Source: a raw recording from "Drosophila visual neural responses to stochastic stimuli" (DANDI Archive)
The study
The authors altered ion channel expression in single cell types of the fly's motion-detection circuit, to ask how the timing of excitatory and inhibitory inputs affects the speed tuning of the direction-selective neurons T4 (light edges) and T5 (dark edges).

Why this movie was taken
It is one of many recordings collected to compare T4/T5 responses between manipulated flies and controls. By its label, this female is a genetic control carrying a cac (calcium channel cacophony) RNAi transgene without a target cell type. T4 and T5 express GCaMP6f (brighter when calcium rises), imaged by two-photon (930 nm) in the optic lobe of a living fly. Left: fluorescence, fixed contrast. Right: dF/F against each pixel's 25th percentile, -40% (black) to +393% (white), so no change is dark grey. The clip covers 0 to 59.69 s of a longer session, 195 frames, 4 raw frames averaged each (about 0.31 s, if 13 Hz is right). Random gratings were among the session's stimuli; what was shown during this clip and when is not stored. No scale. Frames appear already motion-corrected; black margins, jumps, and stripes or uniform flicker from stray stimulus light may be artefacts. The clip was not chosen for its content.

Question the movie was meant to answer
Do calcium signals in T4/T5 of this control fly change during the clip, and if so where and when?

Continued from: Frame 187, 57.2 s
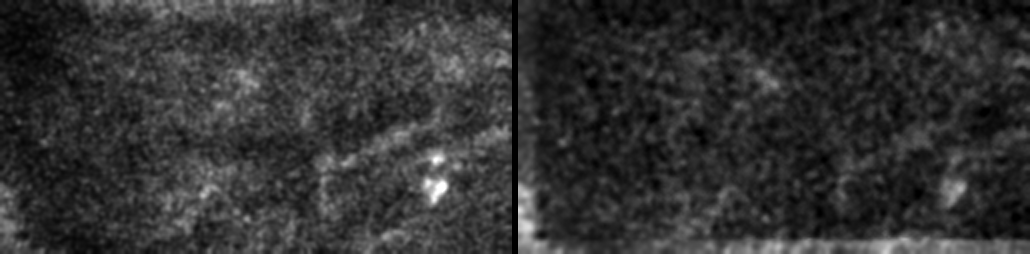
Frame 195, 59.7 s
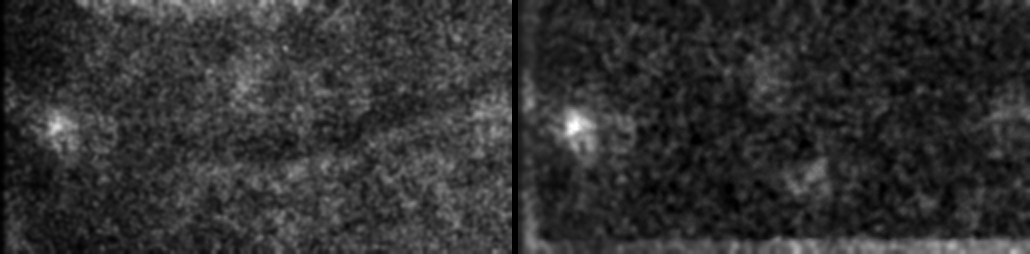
T4/T5 processes enter a fifth bout, and it closely repeats the opening of the first one. By 57.5 s the oblique strand, inner patch and upper far-side neuropil have all risen in dF/F. Activity then concentrates at the band's inner end by 58.2 s and peaks there at 58.8 s as a cluster of spots, probably terminals, while the outer band fades and the inner patch stays active. These are the sites that were active from 8.6 to 10.8 s, and the local dF/F patterns resemble each other frame by frame with a delay of about 48.6 s. A repeated stimulus meeting the same retinotopic cells would do this.

The cluster dims roughly in place over about 0.9 s, a believable pace for GCaMP6f clearance. The paired spots fall back to near rest over the same period, so their brightness at 57.2 s was largely a calcium response.

At 59.7 s a group at the side opposite the oblique band lights up. It is the group that started the first sweep at 11.1 s, and the tissue's landmarks have not moved, so local calcium entry is the likely cause and a new sweep may be starting. The clip ends before its direction can be seen.

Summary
T4 and T5 compare excitation and inhibition arriving from neighbouring points in space. From other work, preferred-direction motion depolarizes them, calcium enters, and GCaMP6f brightens; axons with different preferred directions end in separate lobula plate layers [PMC5582866]. A moving pattern should therefore light local, retinotopic groups in turn.

Here the processes rested near baseline until 8.3 s, then responded in five bouts, four of which contain a travelling sweep. In the first, several groups held their places from 8.6 to 10.8 s, then activity crossed from the side opposite the oblique band to the far side (11.1 to 14.8 s). A weaker second sweep ran the same way (23.7 to 25.8 s). The third (32.9 to 35.4 s) and fourth (45.8 to 47.7 s) ran in reverse. Far-side groups lingered to about 38 s, and a faint local response peaked at 41.2 s. The fifth bout, from 56.6 s, repeated the opening of the first about 48.6 s later.

A repeating moving stimulus, probably edges travelling first one way and then the other, most simply explains this. Tissue landmarks stayed within about 1% of the field width, so displacement does not produce the sweeps.

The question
Yes: T4/T5 calcium changes repeatedly and locally. The strongest changes are along the field edge (12.0 to 12.9 s), in the inner patch (9.5 to 10.8 s and 33.5 to 34.2 s), in probable terminals (33.8 to 35.1 s), and along the oblique band and beyond it (46.2 to 47.7 s and 57.5 to 58.8 s). Local responses are absent or very weak at 0.0, 20.9, 31.7 and 43.4 s.

A nearly uniform brightening also comes and goes, staying at about 30 to 40% dF/F even when no local group responds at 20.9 and 43.4 s. It is probably stray screen light, and only changes above it should be read as calcium.

The answer is fairly firm for where and when. Three other flies of the dataset, two of them the same kind of control, respond at the same times with sweeps in the same directions, so these responses are very probably stimulus-driven. Exact sizes remain uncertain because of alignment faults, possible focal changes and stray light. The stimulus itself is not stored, so the movie cannot establish tuning to direction or speed, and as a control it says nothing about the effect of a manipulation.

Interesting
1. Sweeps in opposite directions follow neighbouring paths. The first two lie mainly closer to the field edge; the later two run along a band about a sixth to a quarter of the field height further in over much of their length. Adjacent lobula plate layers with opposite preferred directions would look like this. Confidence is moderate, because the third bout also lit part of the outer band. Layer-restricted drivers and single-direction stimuli would test it.

2. The uniform light rises around the first and third sweeps and falls around the second and fourth. Bright edges driving T4 and dark edges driving T5 would fit, but confidence is low because the light changes are slower than the sweeps. Recording the screen, or labelling T4 or T5 alone, would settle it.

3. The inner patch keeps its place for one to three seconds during the first, third and fifth bouts while other activity travels. It could be another layer, another preferred direction, or a response to brightening. Confidence is low. A full-field flash and an edge moving along the other axis would separate these.

